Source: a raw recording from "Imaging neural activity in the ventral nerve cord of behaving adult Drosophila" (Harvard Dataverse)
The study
The authors open the dorsal thorax of adult flies to image nerve cord neurons by two-photon microscopy while the tethered animal moves its legs on an air-supported ball.

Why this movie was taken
It is one whole trial of many collected to assess the functional properties of DNa01, a pair of descending neurons, in adult females. A split-GAL4 line (SS00731) drives GCaMP6s (cyan, calcium) and tdTomato (red, activity-independent); white is both. Left: x-z cross-section of the neck connective, cutting axons; 0.145 µm/px horizontally, vertical is depth (scale unknown, spots elongated by optics). Spots are not individually identified and may include other axons; the fly's left/right is unrecorded. Cyan rising relative to red reports calcium; shared shifts or changes suggest tissue motion, which is not corrected. Frames are means of 2 scans, smoothed, fixed contrast. Right: simultaneous infrared side view, one snapshot per frame, so steps and walking direction are not resolved; yellow is a computed tint for pixels that moved; black where video is missing (covers 0.7-235.5 s). 325 frames, 0.727 s apart, 0-235.5 s. Behaviour is spontaneous; no air puff was detected. No control group.

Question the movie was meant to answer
Does calcium in these axons change during the trial, and is any change related to the fly's behaviour or shared between axons?

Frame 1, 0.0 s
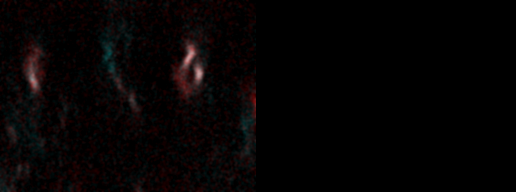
DNa01 is a pair of descending neurons, one per side, whose axons run from the brain through the neck connective to leg premotor circuits in the ventral nerve cord. In other work DNa01 activity has been linked to walking and especially turning, with left-right differences thought to bias steering. When such an axon fires, voltage-gated channels admit calcium, GCaMP6s brightens and then fades over a second or more, so single spikes are blurred into a slow readout of recent firing. tdTomato does not follow calcium and reports where the axon lies and how it moves. The experiment asks whether calcium rises in these axons when the fly spontaneously moves its legs, and whether both sides rise together.

At the start, two tdTomato-positive profiles flank the middle of the connective, probably the DNa01 axons. One is a single elongated streak; the other is ring-like with two bright limbs, perhaps a folded axon or more than one process. Both already carry some GCaMP6s signal with tdTomato, which could be resting fluorescence or ongoing activity; one frame gives no baseline to decide. A faint strand between them, GCaMP-dominated at one end, could be another axon or autofluorescent tissue. Behaviour video has not begun, so the fly's state is unknown.

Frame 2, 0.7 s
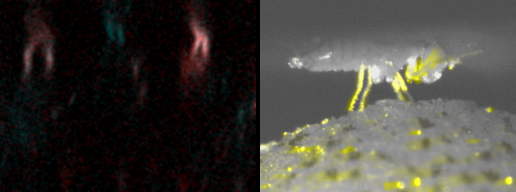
The fly is moving its forelegs beside and in front of the head as behaviour video begins, while its other legs rock slightly on a ball that barely turns. This looks more like head grooming or a shift of posture than walking, though one snapshot cannot name the action.

In the connective, both candidate DNa01 axons and the strand between them shift the same way in depth, and tdTomato changes shape along with GCaMP6s. This is best explained by the nerve cord being displaced, probably by muscle or leg forces. The axon that was a single streak now shows two limbs while the opposite one has become more compact, so the ring-like form noted earlier may have been one axon doubled by averaging two scans during motion, rather than a fold or a second process.

GCaMP6s does not rise clearly relative to tdTomato on either side. Foreleg movement is therefore not accompanied by a detectable calcium increase, but activity begun before the recording could have set this level.

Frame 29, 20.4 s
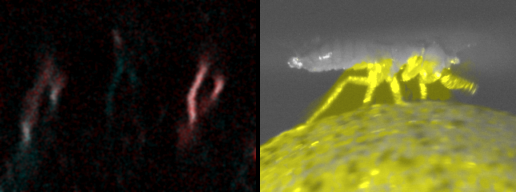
Both candidate DNa01 axons first lose calcium while the fly is hardly walking, then brighten at different times once it sets off. At 1.5-2.2 s the ball is nearly still and the standing legs barely move, while the forelegs sweep in front of the head, consistent with grooming. GCaMP6s falls relative to tdTomato on both sides, reaching a low near 3-3.6 s. Such foreleg movement alone does not keep these axons active.

Strong leg and ball movement, probably walking, begins by 3.6 s. The opposite axon gains calcium first, then drops to a trough at 8.0 s as the stronger-tdTomato axon climbs from 5-6 s to a peak near 8.7 s. The stronger axon stays high until about 16.7 s, with only a shallow dip around a momentary pause at 10.9 s, which suggests sustained or repeated firing blurred by slow indicator decay.

It then falls to a low near 19 s. The fall has begun at 17.4 s, before the ball nearly stops at 18.2-18.9 s and while the opposite axon is at its highest, so the two sides change oppositely, as a steering pair might. The stronger axon's low calcium during vigorous movement at 4.4 and 20.4 s comes just after near-stops, so slow recovery could explain it. Turning cannot be resolved here.

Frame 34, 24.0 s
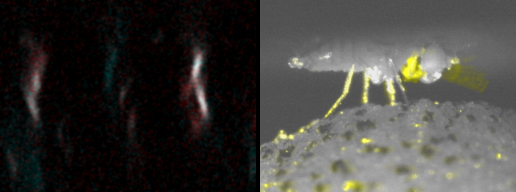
The candidate DNa01 axon with stronger tdTomato enters a second calcium rise. It is still tdTomato-dominated at 21.1 s, but GCaMP6s has climbed relative to tdTomato by 21.8 s and remains high at 24.0 s, consistent with renewed firing. Both axons keep changing between one and two limbs as the tissue moves, yet the brighter axon's higher ratio persists across these shapes, so motion is a poor explanation.

The opposite axon has appreciable GCaMP6s from 21.1 to 23.3 s, mainly in part of its profile, then looks more tdTomato-weighted at 24.0 s while its partner stays high. This again suggests partial independence, though its dim, uneven signal makes that tentative.

The rise begins while the legs are moving. By 24.0 s the ball is nearly still and most legs are planted, with motion remaining around the head and forelegs. Calcium outlasting this apparent pause could reflect slow GCaMP6s decay, continued firing, or a link to foreleg movement; grooming is possible but not established.

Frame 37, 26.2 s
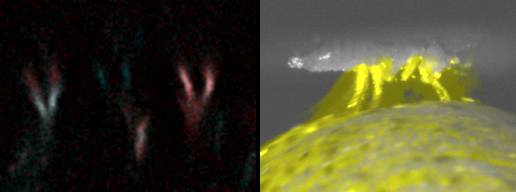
The two candidate DNa01 axons now change in opposite directions as the fly goes from near-stillness to vigorous leg movement, probably walking. In the axon with stronger tdTomato, GCaMP6s falls steadily, from high at 24.0 s to clearly tdTomato-dominated by 26.2 s. That pace fits GCaMP6s clearance after firing drops, so firing probably weakened around the pause or as movement resumed. Meanwhile the opposite axon dips briefly at 24.7 s, then gains GCaMP6s relative to tdTomato from 25.4 s, most clearly in its deeper part at 26.2 s, although its upper limbs stay tdTomato-weighted and GCaMP-dominated haze lies just below.

Both axons switch between one and two limbs together, as expected from shared tissue motion, but motion alone would not readily push their ratios in opposite directions.

By 24.7 s the ball is streaked by motion and the legs are displaced, and this continues to 26.2 s. Falling calcium during vigorous movement does not rule out a walking signal here, because the stronger axon has been slow to follow movement before, and the pause at 24.0 s could still be working through. The pause would not explain its partner's rise, which suggests that a shift of left-right balance, perhaps a turn, adds to it; direction is unresolved.

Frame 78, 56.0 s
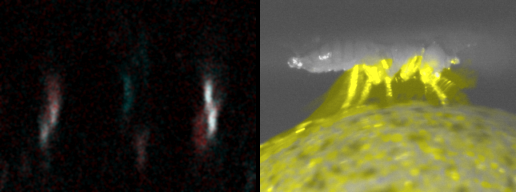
The candidate DNa01 axon with stronger tdTomato regains calcium and holds it longer than before. It is still tdTomato-weighted at 26.9 s, high by about 29 s after some four seconds of renewed movement, and stays high through 56.0 s. This suggests prolonged or repeated firing, since indicator decay alone would not sustain it. The fly stops for a moment at 47.2 s with all legs planted, and the axon dips only slightly, about two seconds later. A dim profile just deeper stays tdTomato-dominated, and the ratio stays high as the axon changes shape, so shared motion is an unlikely cause. That dim profile may be a separate process, or out-of-focus signal.

The opposite axon does not simply follow. It is at its most GCaMP6s-weighted while its partner is still low, at 26-27 s, keeps intermediate calcium to about 42 s, fades to a low near 48 s as its partner is brightest, and has recovered partly from 49 s. Calcium is thus again only partly shared.

Apart from the momentary stop the legs and ball keep moving, probably in walking. Sustained movement now accompanies high calcium in the stronger axon, so the low at 26.2 s was transient; the opposing drift in its partner could reflect a turning bias, but direction is unresolved.

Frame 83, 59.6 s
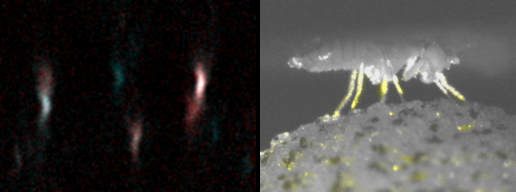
The stronger-tdTomato candidate DNa01 axon is losing the calcium it had held, while calcium in the opposite axon rises clearly, to one of its highest levels so far. In the first, GCaMP6s is high at 56.0 and 56.7 s, slips relative to tdTomato from 57.4 s, and leaves the axon tdTomato-weighted by 59.6 s. This decline over about two seconds suggests that firing weakened and GCaMP6s is clearing, though some calcium signal remains.

In the opposite axon, the GCaMP6s to tdTomato balance grows by about half between 56.0 and 58.9 s and has begun to ease at 59.6 s. The gain is strongest in its deeper part, while its upper part remains tdTomato-weighted. Shared motion would not readily produce opposite changes, but the split along depth could mean that two processes contribute to this profile.

The fly slows briefly at 56.7 s, but the ball is moving strongly again at 57.4-58.9 s as the first axon falls. Only at 59.6 s is the ball nearly still, with most legs planted. The decline therefore starts before the stop, and its partner's simultaneous rise makes a shift in left-right balance, perhaps a turn, more likely than a general loss of drive. Turning remains unresolved.

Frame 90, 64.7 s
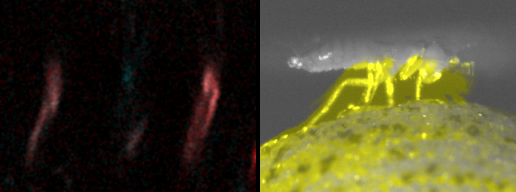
Both candidate DNa01 axons lose calcium together while the fly stands still, the first long complete standstill of this trial. All legs hold their positions and the ball is stationary from 60.3 to 63.2 s. Over that time GCaMP6s fades relative to tdTomato on both sides, including in the deeper part of the opposite axon that was GCaMP6s-weighted at 59.6 s, and both axons are tdTomato-dominated by 62.5-63.2 s. The decay, with a time constant of roughly two seconds, suits GCaMP6s clearing after firing weakens or stops, and it provides a plausible resting level against which the earlier rises stand out. In electrical recordings from other flies, DNa01 is hyperpolarised when a walking fly stops (PMC12279373), which fits this shared fall.

The strand between them stays GCaMP-dominated through the pause, so it does not share this decline and may be autofluorescent tissue. Both axons still change shape during standing, so leg movement is not the only source of tissue motion.

Vigorous leg and ball movement, probably walking, returns at 64.0 s, yet both axons are still at their floor then and have risen only slightly by 64.7 s. Calcium thus shows no detectable lead at this movement onset.

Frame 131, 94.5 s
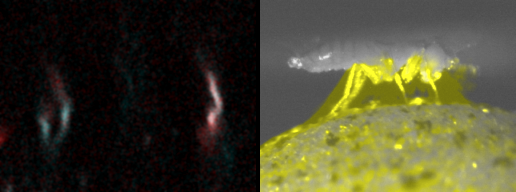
Calcium returns to both candidate DNa01 axons as movement continues after the pause, but on very different schedules. The stronger-tdTomato axon recovers within about two seconds of the restart at 64.0 s, rising steeply at 65.4 s and reaching a plateau by 66.9 s. Its partner stays tdTomato-weighted for nearly ten seconds more, until about 74 s, and is strongly raised by 75.6 s. Walking therefore does not by itself recruit both sides at once. The stronger axon's sustained signal suggests continued or repeated firing.

From then on the balance swings back and forth. The opposite axon is high at 75.6-77.0 s, lower at 79 s, high again at 81 and 84 s, weaker at 88-89 s while its partner is high, and GCaMP6s-weighted once more at 93-94.5 s as the partner falls. Turning could produce such alternation, but direction is unresolved.

Brief stops at 68.3 and 82.1 s are each followed within about two seconds by a dip in the stronger axon. The fall at 93.8-94.5 s is different: legs and ball are moving without interruption, so it is part of the exchange between sides rather than a response to stopping. Each side keeps a tdTomato-weighted portion beside the responsive one, shallower on one side and deeper on the other, so each profile may contain two processes with different activity.

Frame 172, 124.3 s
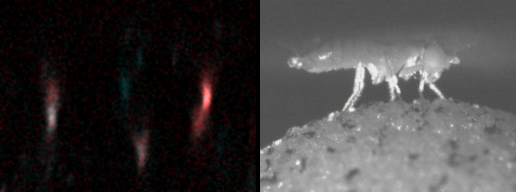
The stronger-tdTomato candidate DNa01 axon sustains its longest high-calcium period since the pause, then loses it as the fly stops. After a dip at 98.8-99.6 s, during uninterrupted movement and while its partner is at its highest, its GCaMP6s stays high from about 101 to 120.6 s, and is low by 124.3 s, while tdTomato remains strong. This suggests prolonged or repeated firing that then weakened, rather than the axon leaving the imaging plane.

The opposite axon moves as its mirror image. It is tdTomato-weighted at 106-108 s as its partner peaks, partly recovers near 112 s, fades again around 114-115 s, and is high at 117.7-118.5 s. It is still raised at 121.4-122.1 s and only then declines, keeping more GCaMP6s at 124.3 s than its partner.

The legs and ball move through 121.4 s, probably in walking, and stop at 122.1 s. The stronger axon has already slipped at 121.4 s, about one frame before the stop, with its partner up, so a shift of balance may have begun the fall and standing then completed it on both sides. This second standstill strengthens the movement link. A deeper profile between the axons comes and goes in both reporters, probably another process shifting through the imaging plane.

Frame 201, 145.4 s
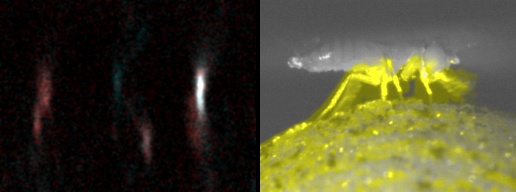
The stronger-tdTomato candidate DNa01 axon regains calcium once the fly starts moving again, then loses and regains it once more around a second, short stop. Its GCaMP6s is still low at 125.7 s as movement returns, rises steeply at 126.5 s and is high by 127.2-127.9 s. It stays high to about 138 s. At 139.5-140.3 s the ball is still and the standing legs hold their places, with the forelegs raised in front of the head, and GCaMP6s falls, bottoming at 140.3 s. Movement is back by 141.0 s and the axon is bright again by 143.2 s, two seconds later. This dip follows the pattern of the earlier stops, so it is a real calcium change and not merely tissue motion spreading the axon.

The opposite axon does not join the first rise. The calcium left in its deeper part is gone by 125.7 s, and it shows only a short gain near 129.4 s before a longer one from 135.9 to 139.5 s, mainly in its deeper part. It then fades through the stop and does not return when its partner does. The gain lasts about four seconds, enough for a bout of firing, perhaps tied to a turn.

The deeper profile between the axons keeps a nearly constant mixture of reporters, so the stronger axon's changes are not a general optical change. At 130.8-131.6 s the ball also moves little while the legs shift, and this axon stays bright.

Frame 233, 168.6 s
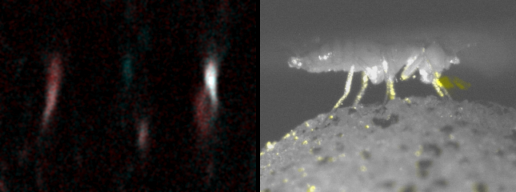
The stronger-tdTomato candidate DNa01 axon keeps its calcium high from 145.4 to 168.6 s without a clear break, extending the period that began after the short stop near 140 s. GCaMP6s clears too quickly to hold this level alone, so firing is probably sustained or repeated.

The dim process just deeper stays tdTomato-dominated. At 149.0 and 157.0 s it seems to double along with the bright axon, as expected if two scans caught both at different positions. This supports a real, quieter neighbour moving with the same tissue, and argues that the axon's high ratio is not optical.

The opposite axon is strongly tdTomato-weighted to about 150 s, near its level during standing although the fly is moving, so sustained walking can leave this side almost silent. It then rises briefly at 150.4-151.9 s, and more weakly at 156-158 s and near 166 s, each time while its partner stays high. The imbalance between sides otherwise persists.

The legs and ball move strongly through 166.4 s, probably in walking, slow at 167-168 s, and are nearly still at 168.6 s, with change confined mainly to the forelegs. Calcium is still high in this first moment of stopping, as expected if GCaMP6s clears over a second or more.

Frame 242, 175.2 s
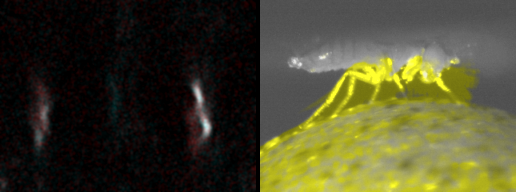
The stronger-tdTomato candidate DNa01 axon loses calcium during a brief pause and regains it after the fly starts moving again. Its GCaMP6s, still high at 168.6 s, has fallen relative to tdTomato by 170.1 s, when the legs and ball are motionless. This answers the last note's question: the lingering signal was probably slow clearance after firing weakened, so this pause resembles the earlier ones.

Vigorous leg and ball movement, probably walking, is back by 170.8 s, yet the axon stays tdTomato-weighted through 171.5 s and is GCaMP6s-bright only by 173.0 s, remaining so at 175.2 s. Calcium thus trails visible movement by roughly one to two seconds. Slow indicator rise could account for some of this lag, so it does not show that firing began after movement.

The opposite axon gains GCaMP6s modestly in its deeper part at 174.4 and 175.2 s, suggesting a weaker, later shared rise. The quiet process beside the stronger axon stays tdTomato-dominated throughout, which argues against an optical cause.

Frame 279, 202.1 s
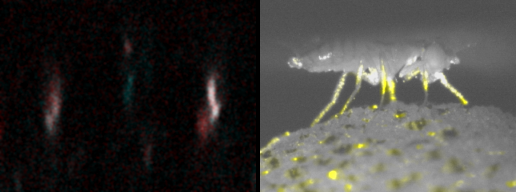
The stronger-tdTomato candidate DNa01 axon holds high calcium through another long bout of movement, then loses some of it as the fly begins to walk in short stretches. Its GCaMP6s is high throughout 175.9-198.4 s, with only a slight dip at 193.3 s, which suggests prolonged or repeated firing. The legs and ball move strongly, probably in walking, to 197.0 s. The fly then slows, stops for about a frame at 198.4 s, moves again by 199.9 s and nearly stops at 202.1 s. Calcium is still high in the stopped frame at 198.4 s, dips mildly at 199.1 s, recovers by 199.9-201.3 s and drops again at 202.1 s. The first dip lags its stop by about one frame, while the second appears in the same frame as the near-stop.

The opposite axon peaks briefly at 175.9 s, has fallen by 177.3 s and is tdTomato-weighted from about 180 to 188 s. Its deeper part regains calcium in two small bouts, at 189-191 s and 192.6-194 s, the second coinciding with its partner's slight dip, and it is low again by 199 s. At 202.1 s it gains a little as its partner drops. Both axons and the strand are doubled by motion at 193.3 s, but shared motion would not readily shift their ratios oppositely. A brief exchange of activity, perhaps during a turn, is plausible though small.

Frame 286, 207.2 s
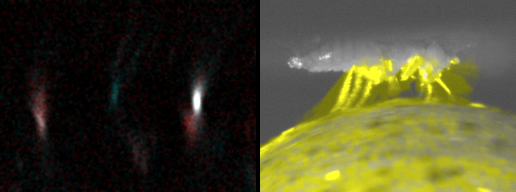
The stronger-tdTomato candidate DNa01 axon regains calcium after the fly sets off again, recovering from a much shallower fall than at 170 s because this near-stop lasted only one or two frames. It is mildly tdTomato-weighted at 202.8 s, when the legs shift but the ball barely moves. At 203.5 s the ball is moving strongly, probably in walking, and the axon's GCaMP6s has recovered partly. It hovers there to 205.0 s, is clearly up by 205.7 s and exceeds tdTomato at 206.4 s in both limbs of the motion-doubled axon; at 207.2 s the axon is a compact, very bright spot, too near display saturation to judge any further rise. Full recovery thus takes two to three seconds of renewed movement. Slow indicator rise could account for part of this, so it does not date the first spikes.

The quiet process beside it stays tdTomato-dominated, even when doubled alongside it, so this is not a shared optical change. The opposite axon remains tdTomato-weighted throughout, losing the small gain it had at 202 s. Restarting movement therefore recruits detectable calcium on only one side here, which could reflect a turning bias, though direction is unresolved.

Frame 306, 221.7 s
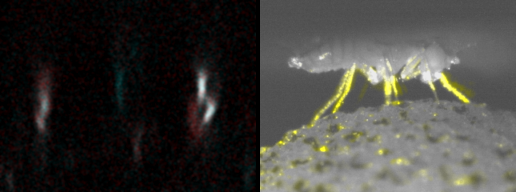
Both candidate DNa01 axons now carry calcium as movement continues, so the one-sided recruitment seen just after the restart did not last. The stronger-tdTomato axon keeps GCaMP6s high from 207.2 to 218.0 s, probably through sustained or repeated firing. The opposite axon, tdTomato-weighted through 210.8 s, gains GCaMP6s in its deeper part from 211.5 s, while its upper part stays tdTomato-weighted.

From 218.0 to 220.9 s the balance shifts: the opposite axon reaches its highest level of this interval, while the stronger axon dips modestly at 218.8-220.2 s. Both are doubled by motion at 219.5 s, but this would not readily push their ratios oppositely, and the opposition holds over several consecutive frames. As at 193 s, a turn could explain the exchange.

The legs and ball move strongly through 220.9 s, probably in walking, but by 221.7 s the ball is nearly still and the legs shift only slightly. The stronger axon's ratio has already begun to recover at 220.9 s, before the fly slows, and is high at 221.7 s. Clearance cannot raise the ratio, so the axon probably fired again during the last of the movement.

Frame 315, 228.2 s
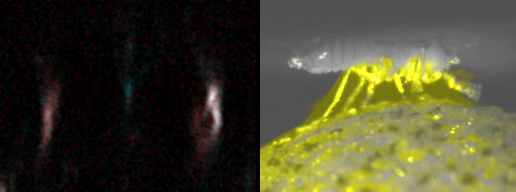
Both candidate DNa01 axons lose calcium during a full stop, and regain it one after the other when movement restarts. The legs and ball are motionless from 222.4 to 225.3 s. The stronger-tdTomato axon is still GCaMP6s-bright at 222.4 s, but both sides are tdTomato-weighted by 223.9 s and remain so at 225.3 s. This order, stop then fall, fits firing that weakens near the stop followed by indicator clearance, with a decay time of roughly two seconds. The deeper profile and the strand between the axons keep their reporter balance, so GCaMP6s detection did not fail generally.

Vigorous movement, probably walking, is back by 226.0 s. The opposite axon responds first: its deeper part is clearly brighter in GCaMP6s at 226.8 s, when the stronger axon is still tdTomato-dominated. The stronger axon then rises steeply at 227.5 s and is GCaMP6s-bright by 228.2 s, as its partner starts to fade. The same order was seen at the first restart, near 4 s. The stronger axon's lag of one to two seconds matches the restart near 171 s, making the movement link repeatable for this axon, although slow indicator rise still hides when firing began. The quiet neighbour remains tdTomato-weighted.

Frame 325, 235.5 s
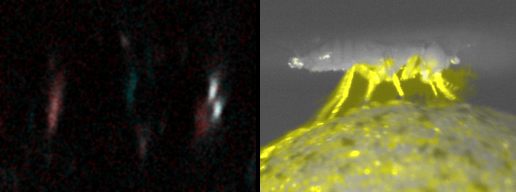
The two candidate DNa01 axons briefly trade calcium as the fly slows, then trade back as movement returns. The stronger-tdTomato axon stays GCaMP6s-bright from 229.7 to 233.3 s, probably through continued firing during walking. As the legs and ball slow to small shifts at 233.3-234.0 s, it loses GCaMP6s relative to tdTomato, becoming more tdTomato-weighted by 234.0 s. The opposite axon, tdTomato-weighted until then, gains GCaMP6s in its deeper part at 233.3 and 234.0 s. The slowing itself could explain the first change but not the second, so a turn near the slowing is possible.

By 235.5 s movement is vigorous, the stronger axon is bright again and its partner is tdTomato-weighted.

Over the trial, calcium does change in both axons. Both lose it when the fly stands, and the stronger axon's follows ball movement by about one and a half seconds. During uninterrupted movement the two sides see-saw: when one rises the other tends to fall (correlation of their reporter ratios about -0.7), while the deeper profile between them follows neither. In other flies the two DNa01 neurons' firing difference tracks turning (PMC12279373), so steering is the likely explanation, but walking direction was not resolved, and neither axon's identity nor causation is established.

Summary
DNa01 descending neurons carry brain commands to leg circuits in the ventral nerve cord. Firing admits calcium, which GCaMP6s reports with seconds-long blur, while tdTomato marks the axon. Both candidate axons lost calcium when the fly stood still or only moved its forelegs before its head, most clearly at about 2-3, 60-63, 122-125 and 222-225 s, decaying over roughly two seconds. The axon with stronger tdTomato lost it after briefer stops too (168-170, 139-140 s, and shallowly at 68, 82 and 198 s), and usually regained it within one to three seconds of renewed movement, probably walking. Between stops it stayed high for long stretches (29-57, 101-120, 143-168, 173-198 s), probably through sustained or repeated firing. The opposite axon's calcium varied more during movement, mainly in its deeper part, and tended to rise when its partner dipped (17-18, 26-27, 58-59, 94, 99, 218-220 s) and to fade when its partner was brightest (48, 107, 144-149, 181-183 s). Tissue motion repeatedly displaced and doubled both axons, but moved them together.

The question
Largely answered for this fly. Calcium clearly changes: the stronger axon is tdTomato-dominated at 63.2, 125.0 and 226.0 s but strongly GCaMP6s-bright at 235.5 s, while its neighbouring process stays tdTomato-weighted. The change is related to behaviour: the stronger axon's GCaMP6s/tdTomato balance follows ball movement with a lag of about 1.5 s (correlation about 0.7), part of which is slow indicator. Low calcium during vigorous movement, as at 4.4, 20.4 and 26.2 s, often just follows a stop, but falls at 94 and 99 s come during uninterrupted movement, so moving is not the whole signal. Sharing has two layers. Stops lower both axons; during uninterrupted movement they oppose each other (correlation about -0.7), whereas the deeper profile between them follows neither. Another trial of this fly shows the same opposition (-0.6). In one trial of a second fly both axons mainly rose together with movement, without clear opposition, so the movement component looks general and the see-saw may not be. Walking direction, axon identity and causation remain unresolved.

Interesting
First, the see-saw between sides. In electrical recordings from other flies, the right-left difference in DNa01 activity predicts turning and DNa01 is hyperpolarised when the fly stops (PMC12279373), which matches both layers seen here. I am fairly sure the exchange is real and moderately sure it reflects steering. Comparing the difference between the axons' ratios with ball rotation in three axes would test it.

Second, a process just deeper than the stronger axon stayed tdTomato-weighted while its neighbour was bright (202.1, 235.5 s). The line sometimes labels two descending neurons per side and also some ascending neurons (PMC12279373), so it may be another neuron, or a process with little GCaMP6s. I am fairly sure it is separate; single-cell labelling and tracing could distinguish these.

Third, the stronger axon sometimes began to fall before a stop (17.4, 57.4, 121.4 s), each time with its partner raised, but after the stop near 169 and 222 s. The early falls may be a turn before stopping rather than a fading walk command. At two restarts (near 4 and 227 s) the opposite axon brightened first, perhaps for a similar reason. Confidence is low; faster imaging or electrophysiology with leg tracking, then timed silencing, would test this.

